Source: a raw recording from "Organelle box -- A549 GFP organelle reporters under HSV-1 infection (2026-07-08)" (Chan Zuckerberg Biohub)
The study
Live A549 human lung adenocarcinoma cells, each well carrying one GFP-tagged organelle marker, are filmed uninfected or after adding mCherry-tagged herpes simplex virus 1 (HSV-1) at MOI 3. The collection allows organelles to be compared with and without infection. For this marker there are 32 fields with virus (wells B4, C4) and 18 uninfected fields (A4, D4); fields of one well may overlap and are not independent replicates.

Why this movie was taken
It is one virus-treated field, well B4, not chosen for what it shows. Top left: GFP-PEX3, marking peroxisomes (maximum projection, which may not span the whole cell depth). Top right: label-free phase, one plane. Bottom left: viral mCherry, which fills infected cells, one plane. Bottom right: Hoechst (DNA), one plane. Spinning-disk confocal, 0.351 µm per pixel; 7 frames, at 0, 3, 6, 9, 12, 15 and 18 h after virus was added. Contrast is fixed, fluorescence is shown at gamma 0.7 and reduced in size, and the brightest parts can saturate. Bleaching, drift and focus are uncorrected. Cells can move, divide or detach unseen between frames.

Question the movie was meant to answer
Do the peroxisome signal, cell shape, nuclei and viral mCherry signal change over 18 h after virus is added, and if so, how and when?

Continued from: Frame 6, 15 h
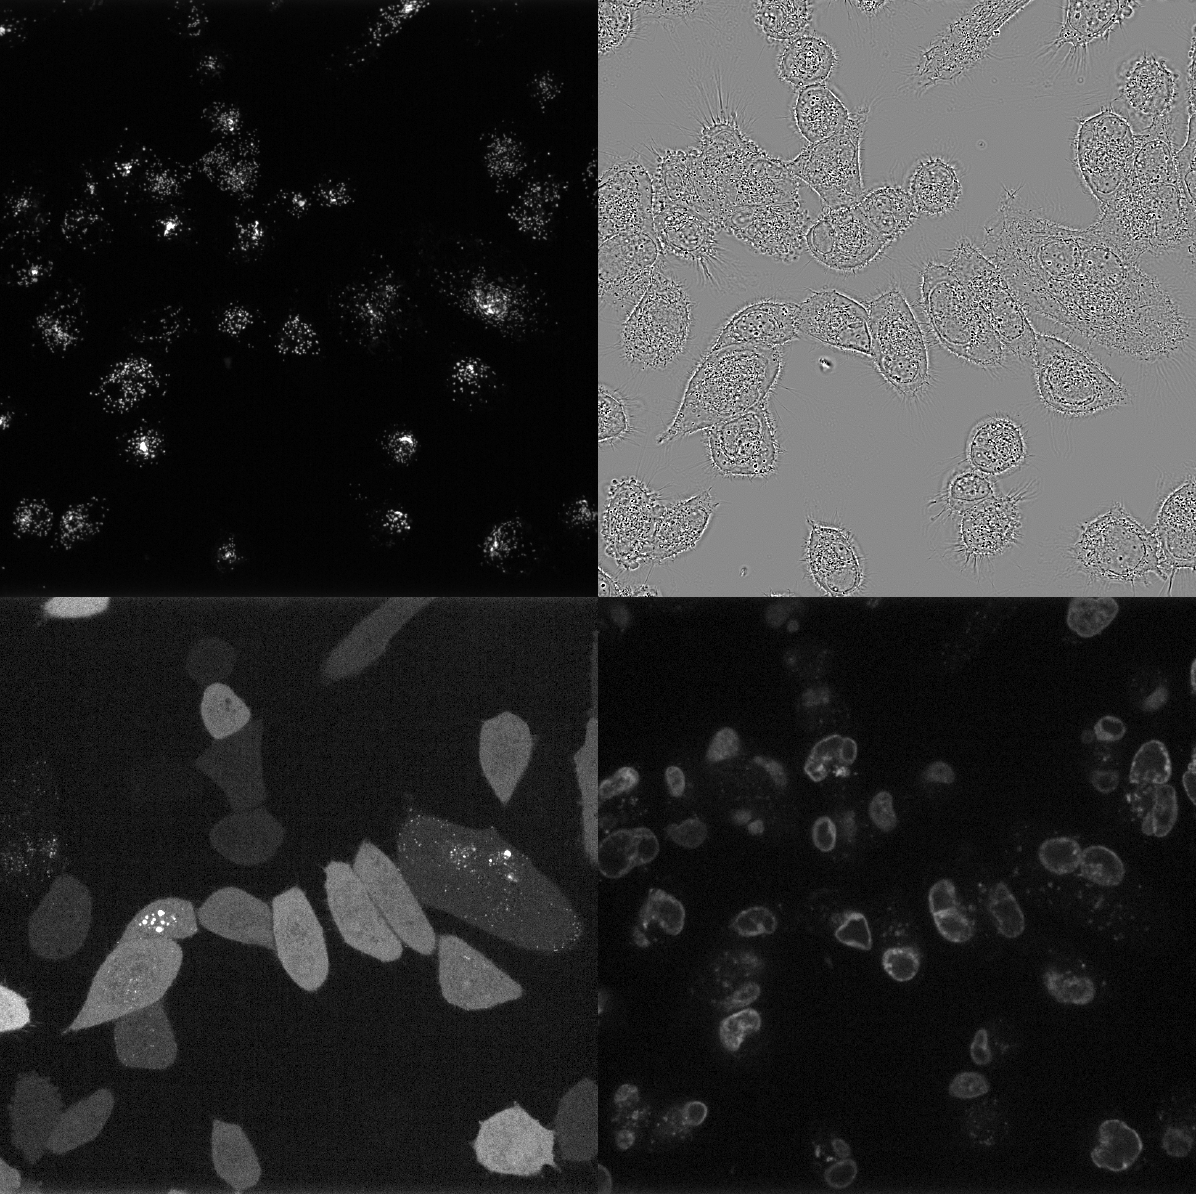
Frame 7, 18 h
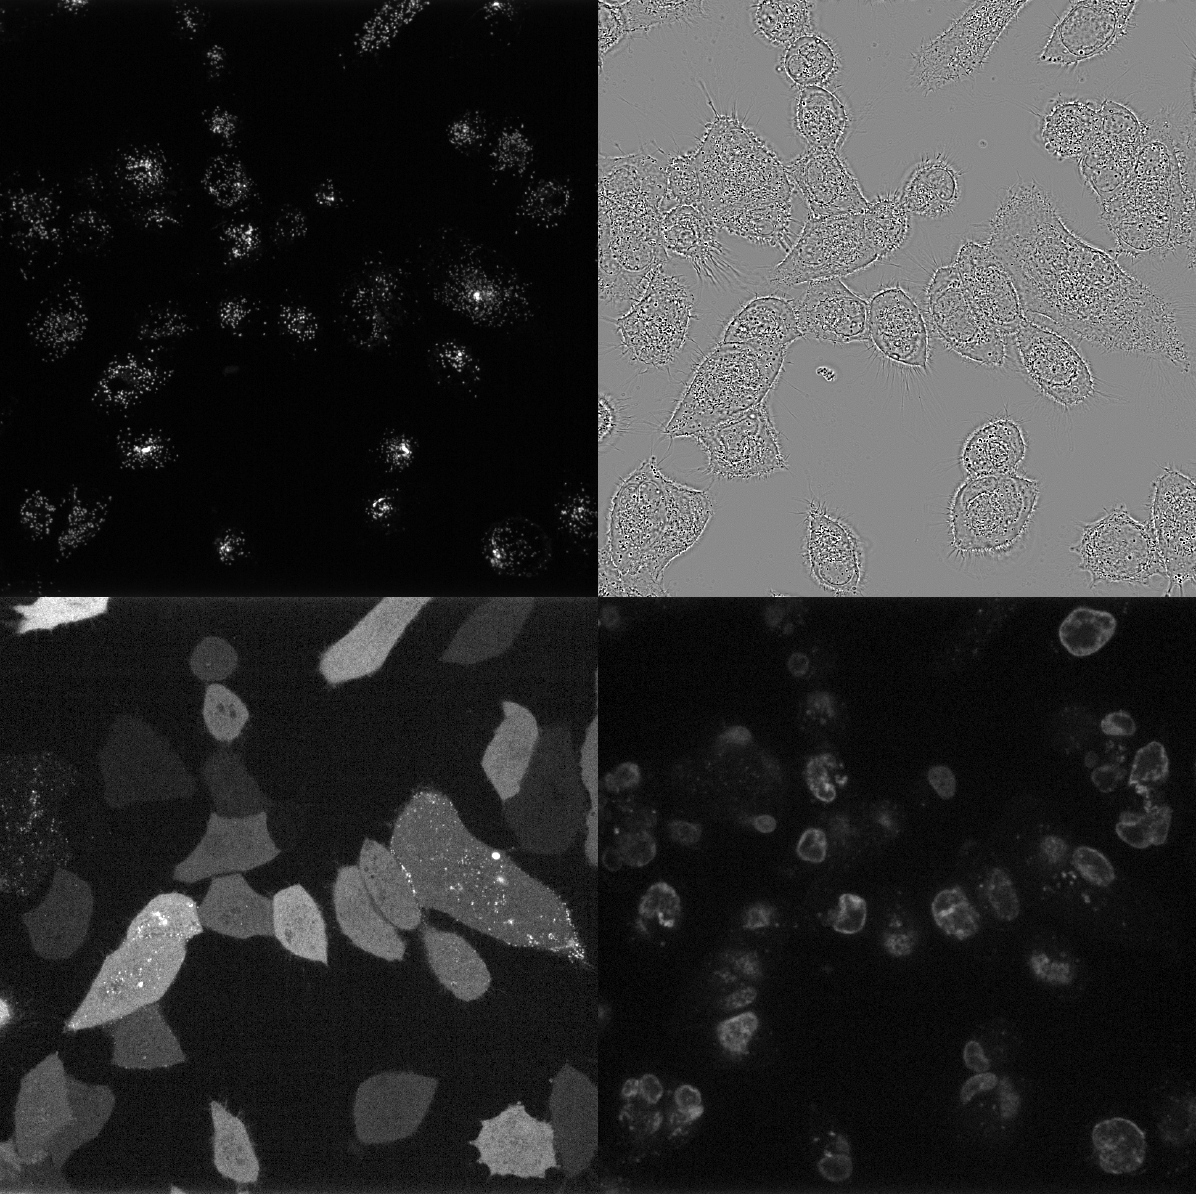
Infection is still recruiting cells, to nearly three quarters of the cell area, while reporter output levels off in earlier ones. New mCherry appears in upper-sheet and right-hand cells, and the upper-edge spindle cell brightens about fivefold. The first cell to light up falls by about a fifth, and the adjoining infected pair and its triangular neighbour have stopped rising or dim slightly. Host shutoff, bleaching or focus could contribute.

The sharply retracted lower-sheet material has respread and become positive, so retraction here is reversible. The two bodies now lie within one outline that contains two nuclei and evenly filled mCherry; rejoining of one constricted cell, cell fusion or overlap cannot be told apart. The infected cells in view mostly remain attached, with no obvious wave of lysis by 18 h.

In the binucleate cell, mCherry puncta spread further through the cytoplasm and gather along its edges, while large bodies in the chain cell become smaller or more clumped. Endolysosomal traffic is a plausible cause; viral egress vesicles are possible, but this reporter cannot identify them.

Rimmed and hollow nuclei persist. Peroxisomes remain punctate, and the newly positive lower-sheet cell keeps a tight cluster, so dispersal does not reliably follow infection. GFP-PEX3 stays at about half its early level across the field, while two uninfected fields hold theirs with more puncta, so the drop accompanies virus treatment; cell height still prevents reading it as a count of lost organelles.

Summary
HSV-1 delivers its genome to the nucleus, replicates there and diverts host synthesis into viral protein, here reported by mCherry. At 0–3 h the A549 cells were flat and attached; one pair completed mitosis, and no mCherry was detectable. By 6 h several cells had retracted, and one cell showed the first faint reporter. By 9 h about nine cells expressed mCherry, and some nuclei had Hoechst-poor interiors with DNA-rich rims, probably because replication compartments displaced host chromatin [PMC6832731]. mCherry covered about a third of the cell area at 12 h, rather more than half at 15 h and nearly three quarters at 18 h, while levelling off or dimming in early cells. Staggered onset could reflect dose, host state or secondary infection. The sheet opened into rounded or narrowed cells with retraction fibres, yet most infected cells in view stayed attached, and some retracted cells respread. Peroxisomes remained punctate, with clusters loosening, tightening or persisting, but total GFP-PEX3 signal roughly halved between 3 and 12 h and then held.

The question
Largely answered for timing, only partly for cause. Viral mCherry starts in one cell at 6 h, is in a minority at 9 h, in more than half by 15 h and still spreading at 18 h. Cell shape changes from 6 h, mostly before detectable reporter and partly reversibly. Hollow or rimmed nuclei appear by 9 h and are common at 15–18 h. Two uninfected fields show no mCherry, no loss of the sheet and evenly filled nuclei, so these changes go with virus treatment; their nuclei also dim, so bleaching explains part of the Hoechst fall. GFP-PEX3 signal and resolved puncta fall here and in two other virus-treated fields but not in those controls. This runs against reports that HSV-1 increases peroxisome biogenesis [PMC9366835]. Reduced synthesis is possible, but rounding can hide peroxisomes from the projection: the binucleate cell lost about two thirds of its signal while rounded and regained part on respreading. No consistent redistribution emerges. Full-depth stacks with per-cell segmentation across wells are needed to count organelles.

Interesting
1. The binucleate cell rounded by 9 h, showed faint mCherry while rounded at 12 h, and had respread by 15 h. Lower-sheet material split into two rounded bodies at 15 h and was one spread, positive outline with two nuclei at 18 h. Early contraction may be a transient host response; two cases make this suggestive only, and fusion or overlap is possible in the second. Frequent imaging with a membrane marker and a ROCK inhibitor, alongside uninfected controls, could test it.

2. mCherry puncta appear by 15 h and spread through the binucleate cell by 18 h, including along its border with the adjoining infected pair. Left-edge cells have puncta with little diffuse signal. Lysosomal reporter, aggregates, endocytosed debris or viral particles are possible; the puncta are clear, their identity is not, and they do not coincide with peroxisomes. LAMP1 and capsid or glycoprotein staining would separate these.

3. A compact cell, apparently a daughter of the 0 h mitosis, remains mCherry-negative at 18 h with a dense peroxisome cluster, yet its nucleus was hollow by 12 h. It may be infected with its reporter silent or delayed, or the hollowing may have another cause. Confidence is low. ICP4 staining and viral-genome detection would distinguish these; blocking secondary spread would test whether late positives came from the inoculum.

